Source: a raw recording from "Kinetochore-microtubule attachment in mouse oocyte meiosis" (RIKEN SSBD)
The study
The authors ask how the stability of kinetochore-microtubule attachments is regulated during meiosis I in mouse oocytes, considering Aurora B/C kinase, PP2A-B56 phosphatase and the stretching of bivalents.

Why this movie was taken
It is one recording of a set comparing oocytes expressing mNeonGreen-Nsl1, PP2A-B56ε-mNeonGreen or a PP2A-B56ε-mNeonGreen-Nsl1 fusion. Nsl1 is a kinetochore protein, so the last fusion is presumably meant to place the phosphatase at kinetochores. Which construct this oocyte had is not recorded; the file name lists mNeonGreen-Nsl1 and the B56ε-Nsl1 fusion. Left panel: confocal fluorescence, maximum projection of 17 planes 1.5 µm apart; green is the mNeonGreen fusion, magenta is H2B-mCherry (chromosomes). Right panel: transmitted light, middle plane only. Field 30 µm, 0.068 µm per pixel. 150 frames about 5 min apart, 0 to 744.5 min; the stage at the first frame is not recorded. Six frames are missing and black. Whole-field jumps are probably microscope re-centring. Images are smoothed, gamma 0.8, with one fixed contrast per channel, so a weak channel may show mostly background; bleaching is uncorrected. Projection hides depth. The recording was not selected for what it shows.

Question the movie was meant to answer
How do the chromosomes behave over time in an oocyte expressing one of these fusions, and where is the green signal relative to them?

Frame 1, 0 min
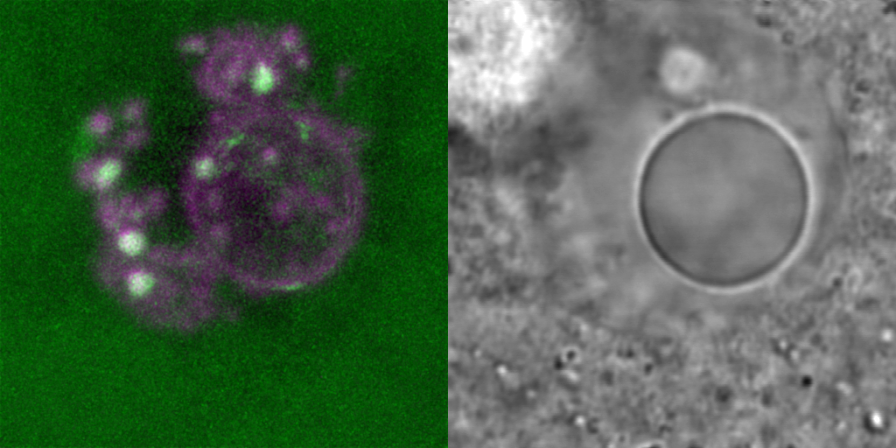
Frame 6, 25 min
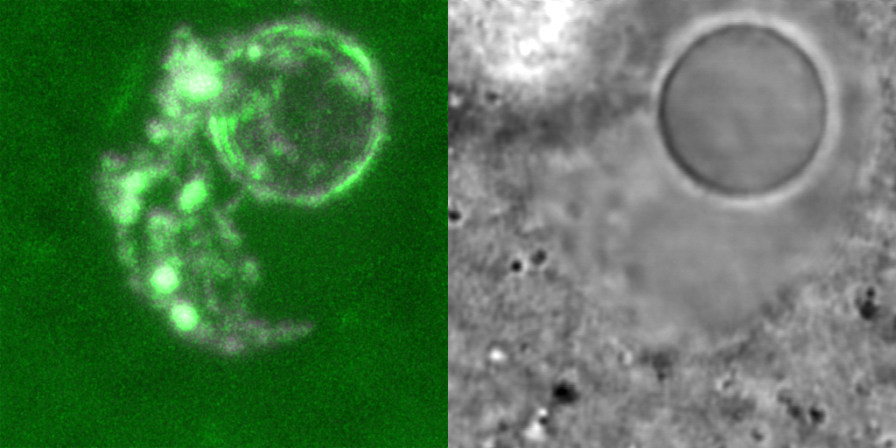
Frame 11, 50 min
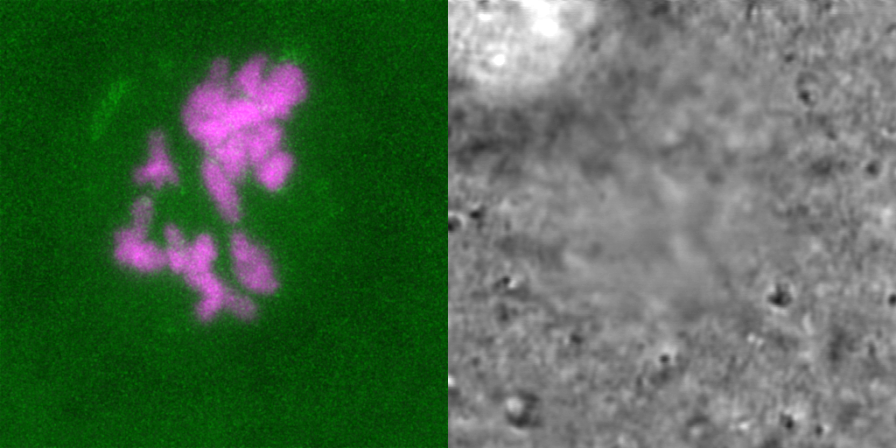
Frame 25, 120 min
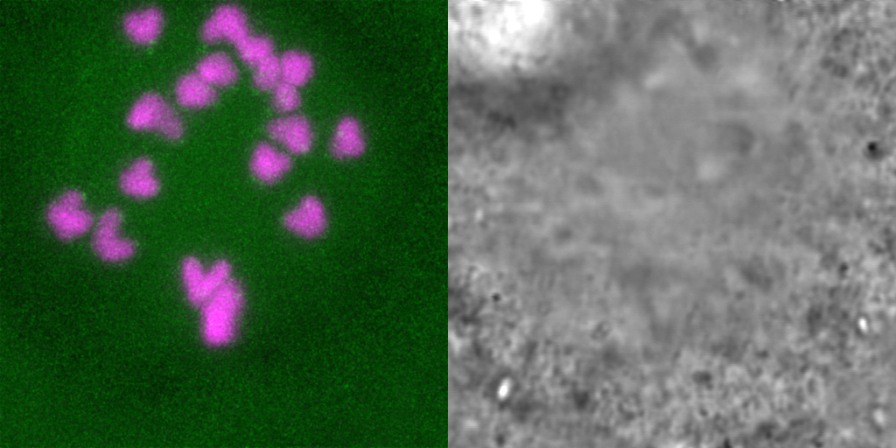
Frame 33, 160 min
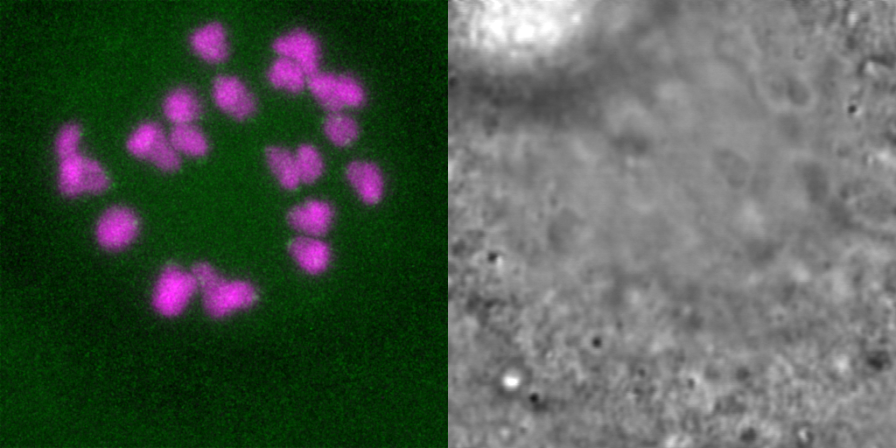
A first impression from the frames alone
The fusion floods chromatin and nucleoplasm as meiosis resumes, then leaves as the nucleus breaks down. Seen: between about 15 and 25 min the fusion brightens first on centromere-like clusters and the nucleolar rim, then on most chromatin, while organelles still stay out of the nuclear area. It is almost gone from chromosomes by 40 to 50 min. Known: Cdk1 activation changes nuclear transport and many chromatin interactions. Inference: a brief import-and-binding step may precede envelope breakdown and be ended by phosphorylation. If the construct carries PP2A-B56, this would briefly load chromatin with phosphatase. A leaky envelope exposing binding sites is the simpler alternative.

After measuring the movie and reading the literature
Kinetochore reporter briefly coats chromatin around nuclear breakdown
In two of four mouse egg cells resuming meiosis, a fluorescent kinetochore or phosphatase fusion strongly coated all the chromatin for about 10 to 15 minutes as the nucleus began to break down (weakly in a third, not detectably in the fourth), and whether it was imported or leaked in could not be tested.

What cannot be shown comes first. There is no nuclear-integrity reporter, no free mNeonGreen, no kinase inhibition and no record of the construct. Import before breakdown, release by phosphorylation and phosphatase loading are all untested.

The pulse itself is real. For 15 min the fusion is lower in the germinal vesicle than in the cytoplasm, apart from centromere-like foci and short rim arcs. Foci, rim and chromatin brighten between 15 and 20 min, all chromatin is outlined by 25, and the signal collapses by 40. Median chromatin green relative to cytoplasm goes from -18 at 15 min to +54 at 30-35 and +22 at 40, with flat integrated H2B and no rise in cytoplasm. Bleed-through, compaction and gain do not explain it.

The order differs from the first reading. Chromatin brightens first. Regions away from chromatin equal, but do not exceed, cytoplasm at 25 min (0.94-0.98) and exceed it at 30 (1.43-1.51), when the nucleolus is already shrunken. The pulse begins before visible breakdown but much of it occurs during it. That sequence is what a leak plus chromatin binding would also give.

Among the other three oocytes, strong coating repeats in one (12, 45, 104, 64, 44 over 15-35 min), weakly in one, and is undetected in the dim, coarsely sampled third. All four nuclei exceed cytoplasm at some point, but only L2 does so with a sharp, full-size nucleolus (1.59 at 40 min); L6 is fading, L10 and the main oocyte shrunken. Those ratios are weaker than they look: signal declines with distance from chromatin, organelle-poor nuclear areas read 1.1-1.3 after breakdown, and L10 is clipped at black.

Could image processing have made it? A maximum projection merges bound material with nucleoplasm and puts cytoplasm above and below the nucleus into the 'nuclear' value, so compartment ratios are uncertain. It cannot create strand-shaped green that appears and vanishes while H2B remains. Fixed contrast saturates the peak; five-minute frames allow only 10-20 min as the duration.

Late growth of kinetochore foci in the main oocyte does not identify its construct, since L10 also shows it. Nuclear entry of cyclin B1 in prophase before permeabilisation is known in HeLa cells (PMC13434721), and Cdk1-regulated B56 recruitment to a chromosome scaffold in human cells. What remains new is a transient chromatin and nucleolar-rim coating in mouse oocytes, strong in 2 of 4; the source paper was unreadable beyond its abstract.

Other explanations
1. Leak or partial pore disassembly exposing chromatin sites, no regulated import: about 45%, slightly favoured by the main movie, challenged by L2.
2. Bleed-through, compaction, gain or focus artefact: under 3%; flat integrated H2B, cytoplasm not rising, green falling as red rises.
3. Generic behaviour of any mNeonGreen fusion: not testable without free mNeonGreen. L10 fills the nucleus with little chromatin coating, but is dim and sampled every 15 min, so it is weak evidence against.
4. Phosphatase-specific loading: about 8%. Main oocyte foci are near background early (18 vs 15 outside, frame 20) and grow to 33-38 by frames 55-80, unlike L6 and L2, but L10's also grow (6 to 28) and low expression would look the same. The pulse also occurs in L6, whose kinetochore signal is strong throughout prometaphase.
5. Sampling explains the differences between movies: possible; a 10-15 min pulse can be missed at 10 or 15 min intervals.

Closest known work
Nearest opened: PMC13434721 (opened at passages): in HeLa cells cyclin B1 moves through pores into the nucleus in prophase, before permeabilisation judged by tubulin entry, an event linked to condensation and envelope tension. Same: nuclear entry of a regulator at M-phase entry. Differs: other protein and cell type, has the integrity test missing here, no chromatin coating described in the passages read.
PMC4703885 (opened at passages): Cdk1 phosphorylation of RepoMan recruits PP2A-B56 to a chromosome scaffold in human (pro)metaphase. No oocytes, no transient pulse at breakdown.
PMC6398977 (opened at passages): B56 alpha and epsilon bind Sgo2 at centromeres; whole-chromatin coating not seen in passages read.
PMC7072534 (opened at passages): PP2A-B56 in mouse oocyte meiosis I; no GV chromatin pulse in passages read.
PMC4373099 (opening only): Mps1 relocates to the nucleus in late G2.
PMC7265330 (opening only): cyclin B1-Cdk1 at pores and kinetochore assembly.
Left as new: a transient whole-chromatin and nucleolar-rim coating by a kinetochore-related fusion in a mouse oocyte, strong in 2 of 4, mechanism unknown.

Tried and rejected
Bleed-through, compaction and upward gain change rejected. First claim that 3 of 3 other movies showed supra-cytoplasmic nuclei with an intact nucleus was withdrawn: the nucleolus is clearly intact only in L2. First hull-based nucleoplasm values for the main movie were rechecked with hand-placed regions; two early regions fell on chromatin (2 and 20 min) and were not used. L6 nucleoplasm after 20 min not used (466 pixels or fewer). DIC-texture map gave no clean nuclear outline. Foci time courses did not identify the construct.

